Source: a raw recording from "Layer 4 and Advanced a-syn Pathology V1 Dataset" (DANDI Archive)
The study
Alpha-synuclein preformed fibrils, which seed Lewy-like aggregates, were injected into mouse primary visual cortex (V1). Neuronal calcium was then imaged in vivo in layer 4 (Scnn1a-Cre:GCaMP8s mice, 3-6 months after injection) and at an advanced stage in Thy1-jRGECO1a mice.

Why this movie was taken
It is one of many runs, not selected for its content. A live Scnn1a-Cre:GCaMP8s mouse is imaged by two-photon 4 months after injection; the file does not say whether it received fibrils or was a control. The run is labelled DG, read as drifting gratings; stimulus times are not stored. GCaMP8s, mainly in layer 4 excitatory neurons, brightens when they fire and does not label aggregates. Left: fluorescence, fixed contrast. Right: same field, dF/F above each pixel's 30th percentile in this clip, black 0% to white +95%; fine speckle is noise and embossed edges are tissue motion. The clip covers 0-59.6 s: 150 frames, each averaging 4 raw frames (10 Hz, raw 460-1059 of 1500), about 0.4 s apart. Frames were resized, rigidly aligned (largest shift 4 px) and smoothed, so brief events are blurred and border strips may be artefacts. Scale not recorded; orientation may be rotated or mirrored.

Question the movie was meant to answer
How are V1 layer 4 neurons active over time during a visual stimulation run at this stage after injection?

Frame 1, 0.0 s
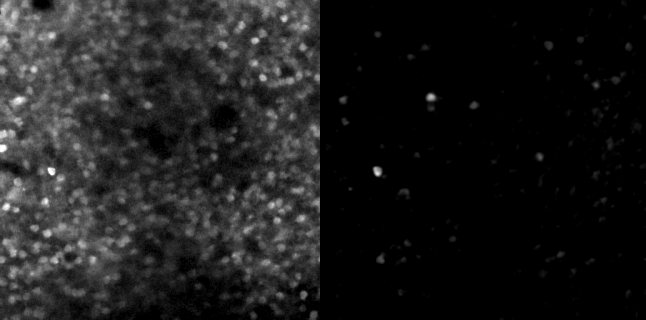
This field is a dense sheet of layer 4 excitatory neurons in mouse V1, several hundred small, closely packed cell bodies set in a hazy glow of GCaMP8s-filled dendrites and axons. The rounded gaps without label are probably blood vessels cut across, and the dim central band may lie under a surface vessel that absorbs light. In healthy cortex these cells receive visual drive from the thalamus, amplify it through recurrent excitation, are restrained by local inhibitory cells and pass it mainly to layer 2/3. Each burst of spikes opens voltage-gated calcium channels, and GCaMP8s brightens as calcium enters the soma. Drifting gratings should recruit different orientation- and direction-tuned subsets in turn; the run asks how that recruitment looks four months after injection, in an animal whose treatment is unknown.

At this moment the network is sparsely active. Two well-separated neurons on one side of the field stand far above their own baselines, so they have probably just fired a burst, while a scattering of others are weakly raised and most sit near rest. Many somata that are bright in raw fluorescence show little dF/F, so their brightness probably reflects indicator level or resting calcium rather than current firing. Whether a grating is on cannot be told.

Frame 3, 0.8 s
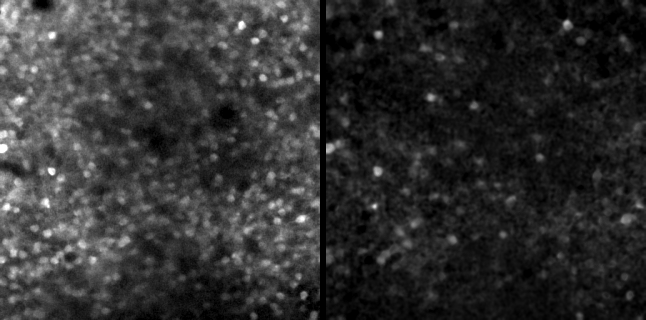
Layer 4 switches from a field-wide quiet state to a raised one, and a partly new set of cells joins the first two. Mean fluorescence, including the haze of dendrites and axons, rises by 23% between 0.0 and 0.8 s. Almost the whole field brightens together, which sideways tissue movement cannot produce, so renewed common drive is the likelier cause. A grating starting or a rise in arousal could supply it.

The two leading neurons barely change: one holds near 58% above its baseline and the other goes from 63% to 57%. GCaMP8s usually falls within a few hundred milliseconds of the last spikes, so both are probably still firing.

Between 0.4 and 0.8 s, separate somata on opposite sides of the field brighten in both raw fluorescence and dF/F, several from near rest to about 50%. Their scatter fits the salt-and-pepper tuning known in mouse V1, with neurons recruited by shared input rather than by spread between neighbours, though spontaneous firing would look similar.

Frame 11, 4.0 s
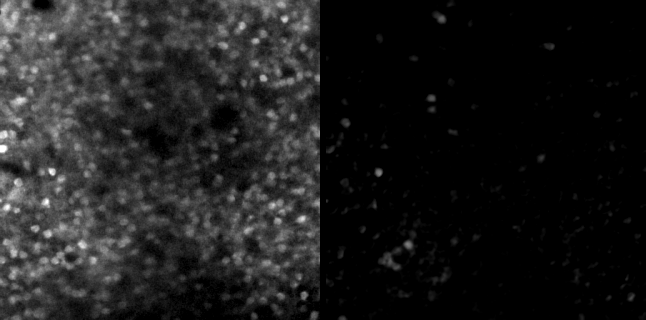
Layer 4 goes through a brief local burst and then drops abruptly into a field-wide quiet phase. By 2.0 s, several neurons bordering a small unlabelled gap, probably a vessel, brighten strongly. They stay high to about 3.2 s and are fading by 3.6 s, so they probably fired together for about a second and then cleared their calcium. Shared input or local recurrent excitation could explain this, though movement of the gap's edge may exaggerate it.

Between 3.2 and 3.6 s, in a single step, the haze of dendrites and axons falls below baseline almost everywhere and many somata dim too. Such a synchronous drop would fit withdrawal of common drive, such as a grating ending or a change in arousal, with lower neuropil calcium. The cell pattern stays as sharp through the drop, so defocus is a weak explanation.

Some cells escape it: one of the two leaders of 0.0 s is still raised at 4.0 s, and a soma that peaked near 2.0 s brightens again at 3.6 s. Firing therefore continues in a sparse subset.

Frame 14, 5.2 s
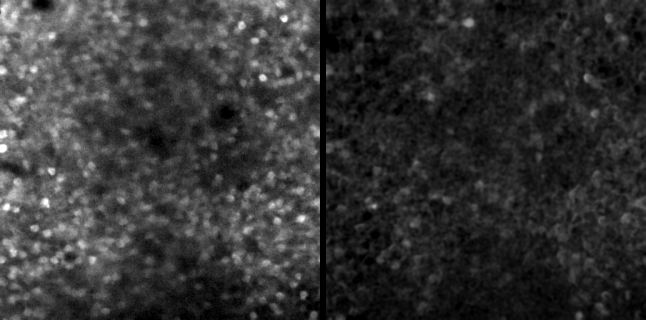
Layer 4 passes through its quietest point so far and then swings into a field-wide rise. At 4.4 s almost all neuropil and most somata sit below baseline, while the neurons around the small gap and a few scattered cells keep fading, as expected when firing stops and calcium is cleared. At 4.8 s the haze of dendrites and axons begins to lift, mainly on one side of the field, and by 5.2 s it is raised everywhere, with mean fluorescence up by about a third in 0.8 s.

The haze rises far more widely than individual somata stand out, so the network is probably receiving renewed common drive, such as a grating starting or a rise in arousal. In layer 2/3 of mouse V1, neuropil is known to follow moving gratings more reliably than nearby cell bodies (PMC5519560). Embossed cell edges mark a small tissue shift, but a shift brightens one edge and darkens the other and cannot lift the whole field.

One soma is clearer evidence of firing: it starts to brighten at 4.8 s and becomes the strongest responder at 5.2 s.

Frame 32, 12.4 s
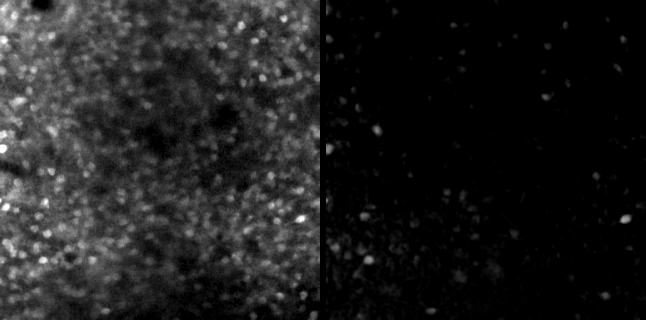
Layer 4 cycles through raised and depressed states while individual neurons fire on their own schedules, ending in a deep field-wide quiet phase. The haze of dendrites and axons drops to baseline at 6.0 s, climbs to a high at 8.8 to 9.2 s with only a shallow dip at 8.0 s, sags through 9.6 to 10.8 s, peaks again at 11.6 s, and has fallen below baseline almost everywhere at 12.4 s. Repeated swings suggest fluctuating common drive, from gratings or arousal.

Somata show selective activity more clearly. The leading cell of 5.2 s is nearly at rest by 6.4 s. One of the two leaders of 0.0 s fires again, rising from about 24% to 82% above baseline by 7.6 s and fading to 21% by 12.0 s. That outlasts GCaMP8s decay, so it probably fired repeatedly. A distant neuron goes from near rest at 7.6 s to more than double its baseline at 8.4 s, the strongest response so far, probably a dense burst. A different neuron peaks near 10.0 s and remains raised at 12.4 s, when a distant cell newly leads. Such turnover fits changing tuned input, but spontaneous firing could produce it too.

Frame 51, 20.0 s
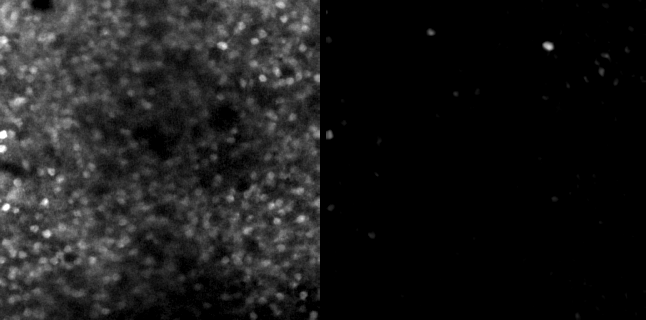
Layer 4 makes two more swings between raised and depressed states, while a few neurons fire with their own timing. The haze of dendrites and axons bottoms at 12.8 s, is up by 13.6 s, falls below baseline at 16.0 s, peaks again near 18.4 s, and is down at 20.0 s. Lows about 4 s apart suggest a repeating grating cycle, though slow changes in arousal could also space them.

The leader of 12.4 s fades, while another soma, near rest then, fires strongly by 13.6 s. It stays bright to 15.2 s and fades by 16.0 s, so it probably kept firing before clearing its calcium. One neuron is strong from 17.2 to 18.4 s, and a different one builds from 16.8 s to a peak near 18.6 s and is fading at 20.0 s.

The clearest firing comes from a distant cell that is weak at 17.6 s, peaks at 19.2 to 19.6 s as the haze is already declining, and is still strongest at 20.0 s, at about 66% above baseline with almost everything else below its own. Shared drive or a uniform focus change cannot explain that; tuned input or spontaneous firing could.

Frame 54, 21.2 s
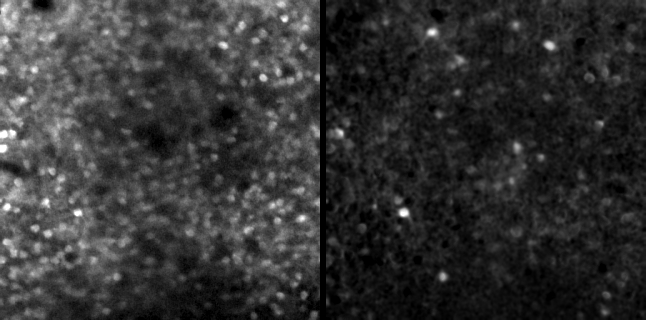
Layer 4 reaches a very deep quiet phase and then leaves it abruptly, recruiting a mixed set of neurons. At 20.4 s nearly everything is below baseline except the leading cell; by 20.8 s the haze of dendrites and axons is up across the field and mean fluorescence has jumped by about 30% in 0.4 s. The tissue hardly shifts between those two moments, and the whole field brightens, so renewed common drive explains the jump better than movement. Its spacing from the earlier lows, near 4 s, fits a grating cycle.

Individual somata add selective firing. One neuron below baseline at 20.4 s starts to rise at 20.8 s and is among the strongest at 21.2 s, in raw fluorescence too, so it probably fired a fresh burst. The cell that led near 18.6 s dips with the quiet phase and rebounds to its former level by 21.2 s, as if driven again, while the leader of 20.0 s stays high throughout.

Near the dim central band, a patch of haze rises about twice as far as the rest, and several somata within it stand out by 21.2 s. Shared local input or recurrent excitation could do this, though low baseline fluorescence there makes dF/F less reliable.

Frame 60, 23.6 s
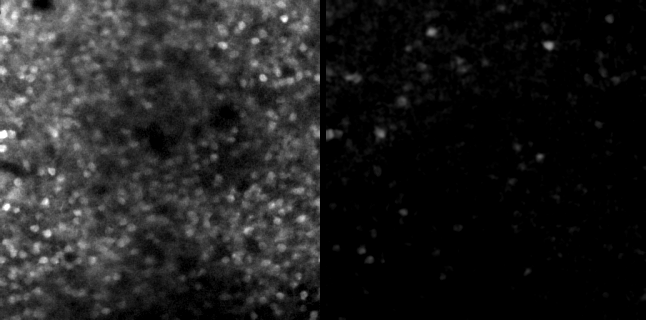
Layer 4 slides back from its raised state into another quiet phase, while a few neurons keep firing. The haze of dendrites and axons is still up at 21.6 s, steps down at 22.0 s to a moderate level that lasts to 23.2 s, and is below baseline over most of the field by 23.6 s. This low is shallower than the one before and comes a little over 3 s after it, still consistent with a roughly 4 s cycle set by gratings or by slow arousal changes.

Individual cells separate from this decline. The brightest neuron at 21.2 s fades over about 2 s, and a second strong cell holds its level to 22.4 s before fading, so both probably fired past the first burst. A third dims to 22.4 s, then brightens modestly at 22.8 s, suggesting a second burst. Another soma emerges from 22.4 s and peaks near 23.2 s as the field falls, so it probably received its own drive.

The patch near the dim central band stays above the rest of the field to about 22.0 s while sinking with it. A soma beside it peaks at 22.0 s as its neighbour fades, so local recruitment there outlasts the first rise.

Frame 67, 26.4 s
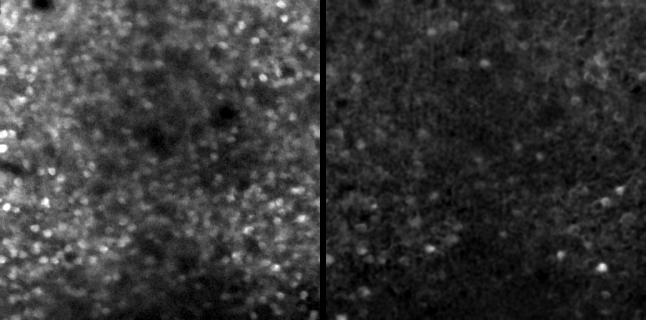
Layer 4 bottoms out at 24.0 s, rises promptly at 24.4 s, sags, and then climbs to a stronger peak, with individual neurons firing along the way. The haze of dendrites and axons goes from below baseline to clearly raised in that first step, 3.6 s after the previous abrupt rise, so the timing still fits a roughly 4 s cycle. It sinks to near baseline by 25.2 s and is highest at 26.4 s. The tissue shifts slightly at 24.4 s, but the lift covers the whole field. The later peak could mean extra arousal or recurrent drive within one cycle.

One soma appears at 24.4 s, becomes strong by 25.6 s, then falls sharply by 26.0 s, consistent with a short burst. A nearby cell is also bright at 25.6 s, peaks at 26.0 s and stays high through 26.4 s, suggesting longer firing. A distant third jumps from near rest to its peak at 26.0 s and is already fading. The leader of 23.6 s gradually fades as calcium is cleared.

At 26.4 s, cells and haze around a small gap rise together, perhaps through shared local input.

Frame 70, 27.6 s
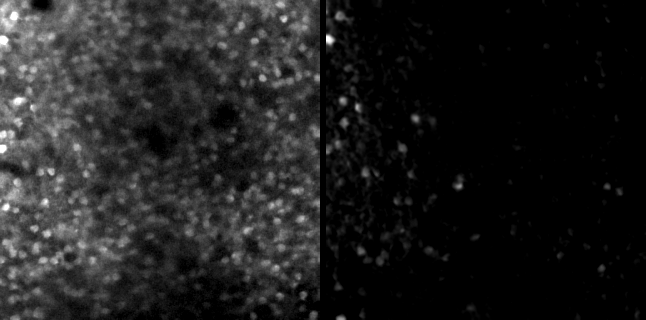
Layer 4 falls into another quiet phase, but this time one side of the field recruits neurons as the rest goes silent. The haze of dendrites and axons weakens from 26.8 s and is below baseline over most of the field by 27.6 s. The strong cell of 26.4 s fades steadily with it, and the group around the small gap holds to 27.2 s before it too is nearly gone, as expected when firing slows and calcium is cleared.

On the opposite side, scattered somata climb from 27.2 s and stand out at 27.6 s, several reaching about 50% above baseline in raw fluorescence. The haze beside them stays close to baseline while that of the silent half falls well below, and one neuron further in emerges mostly in the last step. These cells probably fired together, perhaps through input to one part of the visual map, although tilt of the tissue during a focus shift could favour one side.

The fall begins about 3.5 to 4 s after the one that led to the 24.0 s low, so it keeps the roughly 4 s cycle. Gratings remain a plausible but unproven pacemaker.

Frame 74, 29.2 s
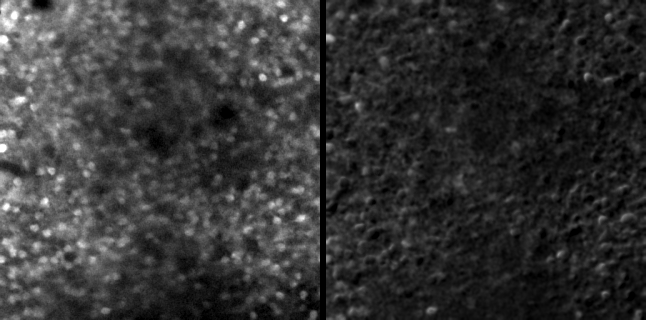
Layer 4 sinks to a still deeper quiet phase, then returns abruptly to a field-wide raised state. The one-sided recruitment of 27.6 s collapses quickly: its haze is gone by 28.0 s and its somata fade together to faint remnants by 28.4 s, as expected when a shared burst ends and calcium is cleared. A cell at the field's edge stays high through 28.8 s, perhaps still firing, though border alignment makes it less reliable. The low of 28.4 s, one of the deepest so far, comes about 4.4 s after that of 24.0 s, close to the earlier rhythm.

At 28.8 s the haze of dendrites and axons lifts faintly, mostly on the side that had been silent, and by 29.2 s it is raised everywhere, with mean fluorescence up by about a third in 0.8 s. Few somata stand out, so this is mainly a neuropil event, probably common drive arriving at grating onset or with arousal. The tissue shifts by 29.2 s and embosses the cell edges, which hides fine detail and could mean the animal moved, but a sideways shift cannot brighten the whole field.

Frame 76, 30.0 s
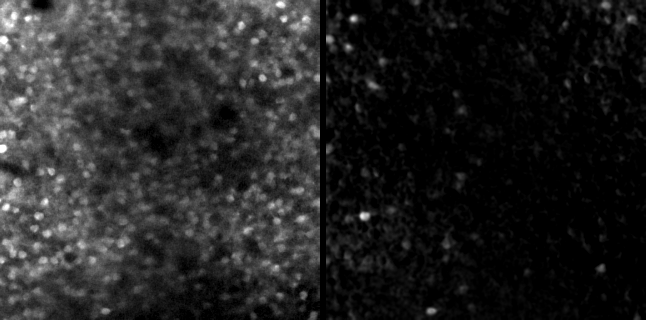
Layer 4 does not hold the field-wide rise of 29.2 s: the haze of dendrites and axons weakens at 29.6 s and is back near baseline by 30.0 s, lower on one side than the other. It settles at an intermediate level, far above the deep low of 28.4 s, so this looks like the end of a brief onset response rather than a new quiet phase. Strong common drive at the start of a cycle followed by adaptation or inhibition would give that shape; a short change in arousal could too.

Individual neurons give better evidence of firing. One soma only weakly raised at 29.2 s brightens sharply at 29.6 s and is the strongest responder at 30.0 s, in raw fluorescence too, so it probably fired through the decline. Its neighbour rises with it but is already fading, suggesting a shorter burst. A distant elongated soma also peaks at 29.6 s and weakens, while a few scattered cells emerge by 30.0 s. Sparse tuned input or spontaneous firing could explain this selective activity.

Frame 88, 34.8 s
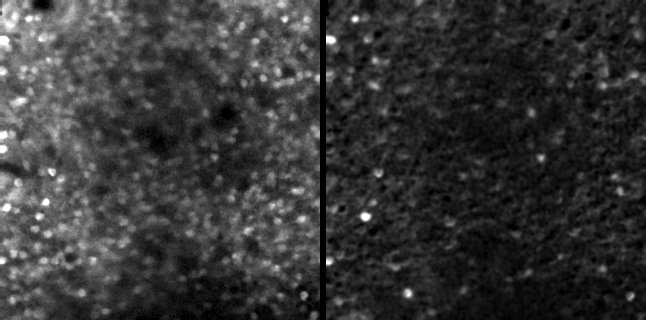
Layer 4 dips and recovers on schedule while a few neurons stay active far longer than the usual brief bursts. The haze of dendrites and axons is up at 31.6 s, drops below baseline over most of the field at 32.0 s, 3.6 s after the last deep low, and is back by 32.4 to 32.8 s. It then eases and is raised everywhere at 34.8 s.

The leading soma stays strong from 30.0 to 34.8 s in both raw fluorescence and dF/F, but not steadily: it peaks at 31.6 s and again at 33.6 s. GCaMP8s would have decayed after a single burst, so this neuron probably fires repeatedly, and a slow drift in resting calcium is unlikely. Such persistence in one cell cannot be tied to synuclein pathology when treatment is unknown.

Other cells take shorter turns. A loose group nearer the dim central band brightens together at 31.6 s, dips in the quiet moment and is only partly restored. The elongated soma fades at 32.0 s, then peaks near 33.6 s, when a nearby cell joins it. A few separate somata newly stand out at 34.8 s, including one far from the leader, and probably mark fresh firing.

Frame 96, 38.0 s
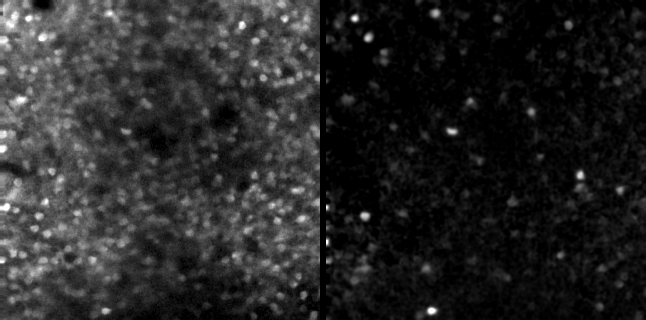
Layer 4 shows only a shallow dip in shared activity over this interval, while scattered neurons fire at different times and for different lengths. The haze of dendrites and axons sinks from its 34.8 s rise to near baseline at 35.6 to 36.8 s, lifts strongly at 37.6 s and is falling at 38.0 s. A low was due near 36 s if drive repeats every 4 s, and here it is weak. The tissue also distorts unevenly from about 35.6 to 37.2 s, so the animal may be moving; running is known to raise V1 activity and could fill in the dip.

The strong soma of 34.8 s fires again at 36.0 s, jumping from 90% to about 150% above baseline, then declines to 38.0 s. Its close neighbour is near rest to 35.6 s, jumps with it to about 95% and is weak by 37.2 s, so the two probably shared a burst. Two distant neurons, one elongated, brighten mostly in one step at 37.6 s in both raw fluorescence and dF/F, along with several others. Both stay prominent as the haze falls, so a uniform focus change cannot explain them; tuned input or spontaneous firing could.

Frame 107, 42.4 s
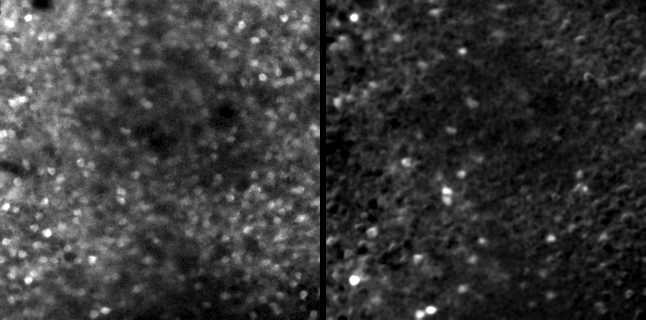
Layer 4 spends about 2.5 s in a shallow, uneven quiet phase, then re-enters a raised state, but several neurons begin firing before the field recovers. The haze of dendrites and axons hovers around or just below baseline from 38.4 to 41.2 s, lowest at 38.4 and 40.8 s. The elongated soma and other leaders of 38.0 s fade, consistent with slowing spiking and calcium clearance.

Within this lull, one soma goes from weak at 38.8 s to more than double its baseline at 39.6 s and climbs further to 42.4 s, so it probably keeps firing. One of two touching somata also emerges at 39.6 s, whereas its partner stays weak until it jumps at 42.4 s, so they begin at different times. By 40.8 s, an earlier leader that had dimmed brightens again together with its immediate neighbour. Shared tuned input or local excitation could recruit such a pair.

The haze rises across the field from 41.6 s and is highest at 42.4 s, when more somata are active than at any earlier moment. The somata that rose beforehand show that renewed drive reached selected cells first.

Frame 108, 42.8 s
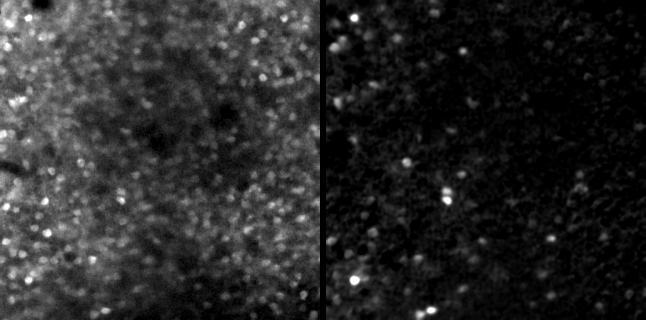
Layer 4 loses most of its field-wide rise within 0.4 s while its active neurons carry on. The haze of dendrites and axons falls from its 42.4 s peak to just above baseline, lower on the side with few active cells. GCaMP8s can decay this fast when drive weakens, and nearly the whole field dims together, so the end of a brief shared response is the likelier reading. Embossed edges weaken too, but a sideways shift of the tissue would not dim everything.

The neurons that began firing during the earlier lull barely change: the leading soma, the neighbouring pair and several scattered cells stay bright, so they probably keep spiking on selective input. In the two touching somata, the late one climbs from about 69% to 106% above baseline while the early one drops from 98% to 77%, in raw fluorescence as well as dF/F. That divergence suggests each fires on its own, making spillover alone an unlikely explanation for their joint activity.

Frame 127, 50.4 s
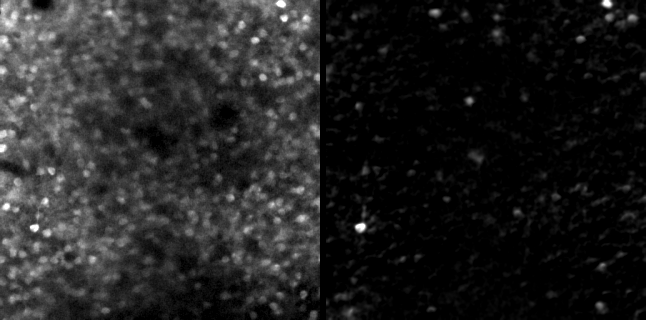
Layer 4 hands activity to a new set of neurons, while shared activity swings between deep quiet and raised phases. Of the touching pair, the early soma is near rest by 44.0 s and the late one fades to weak by 46.4 s. The leader that began near 39.6 s stays about double its baseline through 46.4 s, is weak by 48.0 s and near rest by 50.4 s. A distant soma stays strong longer, is still clearly raised at 48.0 s in the deep quiet, and fades by 50.4 s. Both probably kept firing through at least one quiet phase before spiking slowed and calcium was cleared.

The haze of dendrites and axons is low at 44.4 s, raised from 45.2 to 47.2 s, almost silent at 48.0 to 48.4 s, up across the field at 49.2 s and back near baseline at 50.4 s. The two deep lows are about 4 s apart, as expected of paced drive. The tissue shifts at 49.2 s, but the whole field brightens.

One soma near rest at 49.2 s leads by 50.4 s, in raw fluorescence too. A thin signal beside it also brightens, perhaps a proximal dendrite or a small neighbour. A group near the far edge also emerges, partly from 49.2 s, probably through tuned input or spontaneous firing.

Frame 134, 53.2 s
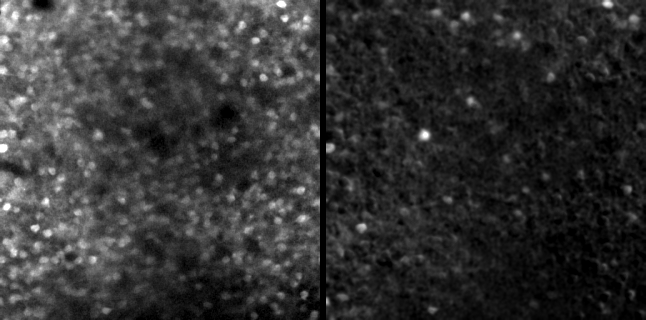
Layer 4 passes the lead from one neuron to another across a deep quiet phase. The leader of 50.4 s stays strong to 51.6 s, falls by 52.4 s to about 40% above baseline, and is rising again at 53.2 s, so it probably slowed its firing rather than stopped. The small signal beside it now looks like a separate spot, so it is more likely a neighbouring cell than a dendrite.

A soma near the dim central band appears at 51.2 s and is strong by 51.6 s. It drops to about half that level at 52.4 s, when the haze of dendrites and axons is almost silent, and roughly doubles again to lead at 53.2 s. This neuron follows the shared swing but stays above its baseline throughout, as if paced input were added to its own drive. Several cells elsewhere emerge together at 51.6 to 52.0 s and weaken, while the far-edge group fades.

The haze rises across the field at 52.8 s. The deep lows at 44.4, 48.0 and 52.4 s are close to 4 s apart, and the dip at 50.4 s was shallow, so a roughly 4 s pacing of shared drive fits.

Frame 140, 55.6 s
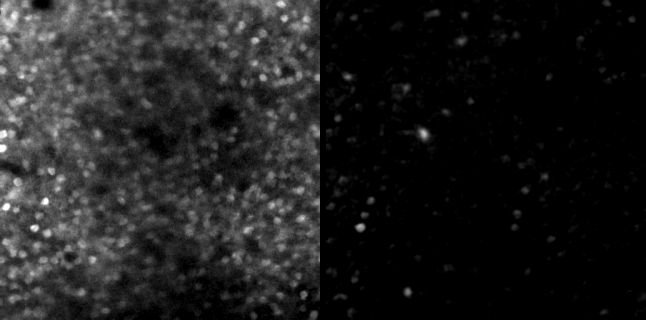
Layer 4 loses its shared rise and ends in another quiet phase, while two neurons keep firing and a few join late. The haze of dendrites and axons falls to near baseline by 53.6 to 54.0 s, climbs again to 55.2 s and is below baseline over most of the field at 55.6 s, a little over 3 s after the last deep low. The raised period between lows again starts with a brief peak and then sags, as if an onset response were followed by weaker drive.

The leader near the dim central band weakens by 54.4 s and rebounds by 54.8 s, probably with a second burst. The neuron that led at 50.4 s, already rising at 53.2 s, recovers to over 80% above baseline by 53.6 s and peaks at 54.8 s, in raw fluorescence too, so it was driven again after a partial pause. Small cells beside it and a more distant soma emerge at 54.8 s; shared or tuned input could recruit them.

Both strong cells dim with the haze at 55.6 s, which fits withdrawal of common drive, and both remain well above baseline.

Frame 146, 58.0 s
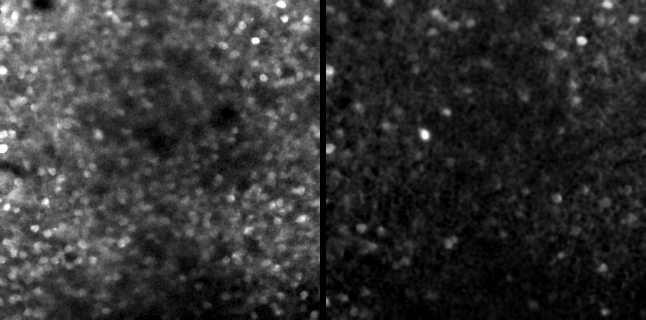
Layer 4 leaves its quiet phase with a sparse burst of firing, then recruits a local group of neurons on the far side of the field. The low spans 55.6 and 56.0 s, about 3.6 s after that of 52.4 s and in keeping with the roughly 4 s cycle. At 56.4 s the strongest soma of 55.6 s more than doubles its signal and a smaller nearby neuron jumps from near rest to about double its baseline, while the haze of dendrites and axons lifts only weakly. Such selective rises probably mean fresh spiking from shared or tuned input. The soma near the dim central band has now surged on leaving two successive quiet phases, as a neuron driven by repeating input would. The smaller cell fades through 58.0 s, but the leader stays high and probably keeps firing.

A distant neuron follows a later course: faint at 56.8 s, strong at 57.2 s, peaking near 57.6 s in raw fluorescence too. Several cells around it emerge by 57.6 to 58.0 s, perhaps through common input or recurrent excitation. The haze dips at 57.2 s and is raised broadly by 58.0 s.

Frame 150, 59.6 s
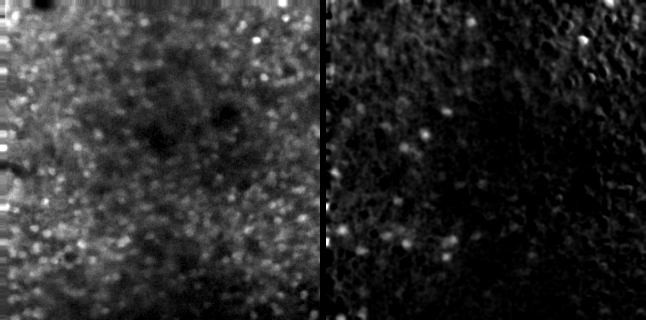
Layer 4 ends the clip with its highest shared activity and then a partial decline, as a small new group of neurons becomes active on one side. The haze of dendrites and axons peaks at 58.4 s, the highest of the clip, eases from 58.8 s, and at 59.6 s is still slightly above baseline on average, with the opposite side lower. This is not a quiet phase like the one at 56.0 s; the next low would be due only about now. The tissue distorts unevenly at 59.2 to 59.6 s, embossing first one side and then the other, and raw fluorescence looks softer, so the animal probably moved and small changes here are unreliable.

The earlier leader dims steadily, probably as its firing slows and calcium is cleared. The distant neuron of 57.6 s stays bright to the end, while its surrounding group is largely gone by 59.2 s, so its firing was probably sustained and theirs brief.

Several separate somata on the other side rise through the last second and stand out at 59.6 s, some by 50 to 60% in raw fluorescence. Shared local input could recruit them, as at 27.6 s, but tilt during movement could favour their side.

